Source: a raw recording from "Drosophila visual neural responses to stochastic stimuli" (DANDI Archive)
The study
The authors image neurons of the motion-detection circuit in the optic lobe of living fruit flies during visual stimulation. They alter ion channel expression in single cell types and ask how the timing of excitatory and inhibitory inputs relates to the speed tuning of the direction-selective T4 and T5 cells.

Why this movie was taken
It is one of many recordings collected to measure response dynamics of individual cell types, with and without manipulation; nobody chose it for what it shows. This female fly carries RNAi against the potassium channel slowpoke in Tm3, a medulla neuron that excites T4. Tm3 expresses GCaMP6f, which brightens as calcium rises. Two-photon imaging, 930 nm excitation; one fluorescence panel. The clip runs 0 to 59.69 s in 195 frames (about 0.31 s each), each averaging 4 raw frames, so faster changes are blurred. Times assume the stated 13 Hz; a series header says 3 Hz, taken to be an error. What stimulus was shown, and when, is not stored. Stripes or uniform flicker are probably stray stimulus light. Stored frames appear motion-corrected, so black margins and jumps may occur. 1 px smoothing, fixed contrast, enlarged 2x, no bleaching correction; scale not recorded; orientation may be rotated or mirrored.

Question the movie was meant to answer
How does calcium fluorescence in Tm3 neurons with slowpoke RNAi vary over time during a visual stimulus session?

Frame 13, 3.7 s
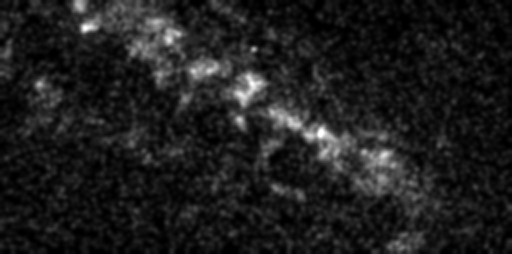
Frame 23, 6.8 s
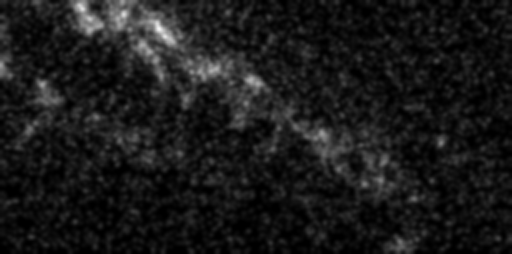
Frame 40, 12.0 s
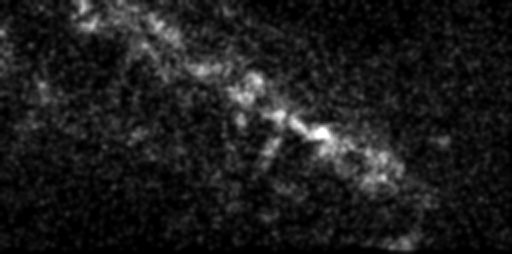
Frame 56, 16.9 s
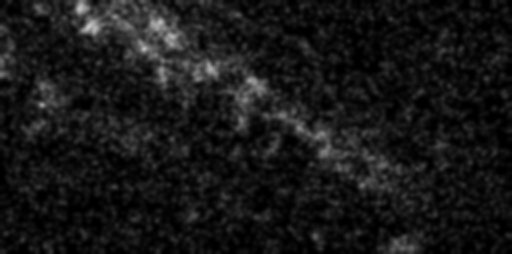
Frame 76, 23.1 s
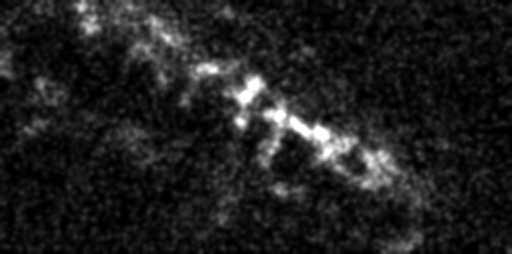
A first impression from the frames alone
Tm3 activity may follow two alternating response sequences that repeat every 20 s, not one 10 s cycle. The earlier notes compared only the 22.2-25.5 s and 42.2-45.5 s phases. The first phase fits the same pattern. In the middle arbors, odd phases peak near 2.2, 22.2 and 42.2 s and dip near 2.5, 22.5 and 42.5 s. They dip or collapse near 4.3, 24.3 and 44.3 s and rise again near 5.5, 25.5 and 45.5 s. The opposite end brightens at 4.9 and 24.9 s. Even phases share a different course: a bright middle varicosity near 12.0, 32.0-32.3 and 52.0-52.6 s, the initially dim end raised near 13.5, 33.8 and 54.2 s, and the opposite end peaking at 14.2, 33.5 and 54.2 s. The alignment rests on noted times and selected frames. If it holds, the likeliest cause is two fixed stimulus segments, each shown three times, so this clip would contain repeat trials although the stimulus record is missing. The match is imperfect, especially for the opposite end.

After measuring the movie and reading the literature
No 20-second alternation detected in Tm3 responses
The fly's Tm3 neurons light up about every 10 seconds, but in this one-minute clip the fine pattern inside the bursts does not detectably repeat in every second burst, so the suspected pair of alternating sequences is not supported.

Tm3 is an ON neuron of the fly medulla that excites T4. In this clip its arbors brighten in six phases about 10.0 s apart, each about 5 s long. The first reader proposed that odd and even phases carry two sequences, each given three times at 20 s. The test of that claim came out against it; the stimulus log and source Methods could not be checked.

Several named events are real. In 3 of 3 odd phases the middle arbors peak near 2.2 s, dip near 2.5 s and are low near 4.3 s (frames). The resemblance then fails: at 4.9 s they read 1.50, 0.20 and 1.30. The early peak and dip also appear in 2 of 3 even phases, so they may be a shared onset response (inference).

Comparing ten regions across all phase pairs, with the common envelope removed, odd/even grouping gives no significant advantage (contrast 0.042, p=0.33; fifth of ten groupings), and no lag of 10, 20, 30 or 40 s exceeds phase-shifted surrogates (p=0.89, 0.50, 0.80, 0.77). Implanted repeats sharing 30% of variance are detected with power 0.88. The first reader's refutation criterion is met statistically, although the raw mean at 20 s is slightly the largest (0.40 against 0.33).

One result leans the other way. Mean activity and frame-to-frame change are higher in all three odd than all three even phases. That is p=0.1 at best, two of four statistics, and the mean split recurs in 0 of 5 other movies. Two alternating stimulus classes therefore remain possible (about 8%).

No 20 s alternation appears in 0 of 5 other flies, where power is lower (0.37-0.62 at 30% shared variance). All 5 share the 10 s cycle, including 2 controls and 1 NaChBac fly, so it probably follows the stimulus schedule. Background fluctuation is larger in active phases in 6 of 6 movies, even after cell signal is regressed out, though weakly in one. That fits flicker alternating with a steady screen; the cause is untested.

Averaging four raw frames hides faster structure, and this excerpt is 780 of 11577 raw frames with three blocks per parity. Either could hide a weak or longer repeat; choosing stills from so few blocks can also create apparent matches. One movie hints at a 30 s repeat (p=0.02, one of 22 tests), absent in the main movie. The nearest paper opened, PMC6823504, uses stochastic flicker in Mi1; nothing new about Tm3 remains.

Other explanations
1. Two fixed segments alternating, three presentations each (first reader). For: early odd-phase timings agree in 3 of 3; 20 s lag largest raw mean in a check and largest fast value in a check. Against: odd pairs 0.19, -0.27, -0.08; even pairs 0.15, 0.24, 0.09; p=0.50 at 20 s; implants found with power about 0.9. About 3%.

2. Two stimulus classes alternating with fresh content. For: mean activity and frame change separate odd from even phases 3 against 3. Against: p=0.1 at best for one statistic, two of four statistics do not separate, and 0 of 5 other movies show the mean split. About 8%, not excluded.

3. A 30 s repeat. For: rec_15983265 p=0.020, with a burst near 17.9 s recurring near 48 s; rec_15982461 p=0.12. Against: one of 22 uncorrected tests; main p=0.80. About 4%.

4. One identical sequence every 10 s. Against: p=0.89 in main. About 1%.

5. Stray light or motion making the matched dips. For: dark corner low at 2.5 and 22.5 s (8.2, 6.8 against about 11). Against: dips persist after background subtraction. Minor contributor at most; it overlaps with the other explanations.

6. The cycle is spontaneous or due to slowpoke RNAi. Against: present in 2 of 2 control and 1 of 1 NaChBac flies. Below 1%.

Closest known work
PMC6823504 (opened, passages read) is the nearest paper read. Same: two-photon imaging at about 13 Hz of a fly medulla neuron upstream of motion detection during stochastic flicker. Differs: Mi1 rather than Tm3, ArcLight and iGluSnFR rather than GCaMP6f, about 10 min full-field stimulus; the passages read describe no 5 s blocks or alternating repeats. Nothing is left as new here.
PMC9474608 (source paper): tried, not available.
PMC8371135 (not opened, abstract seen): inputs to OFF-pathway T5 cells; different neurons.
PMC13211874 (not opened, abstract seen): feedback inhibition on neurons upstream of T4/T5; no repeat-sequence claim in the abstract.

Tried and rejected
Background subtraction: no change (contrast 0.027). Early and late windows: contrast -0.016 and 0.028. All 10 groupings: odd/even unremarkable. Background light as stimulus proxy: main lag-20 s p=0.69, parity p=0.48; residual after regressing out cells p=0.74 and 0.27, but with no implant control for this signal, so uninformative rather than negative. In a check the background gave high raw 20 s values in rec_15983265 (0.54) and rec_15982461 (0.49); both were under the single-pair surrogate 95% limits (0.60, 0.61) and gave p=0.79 and 0.53 in a check, where the period for rec_15983265 was set to 10.0 instead of 10.2 s. Registration: shifts too small. Continuous lag scan: still contains envelope structure, so not used for a p-value. The 30 s lag was kept only as a lead.

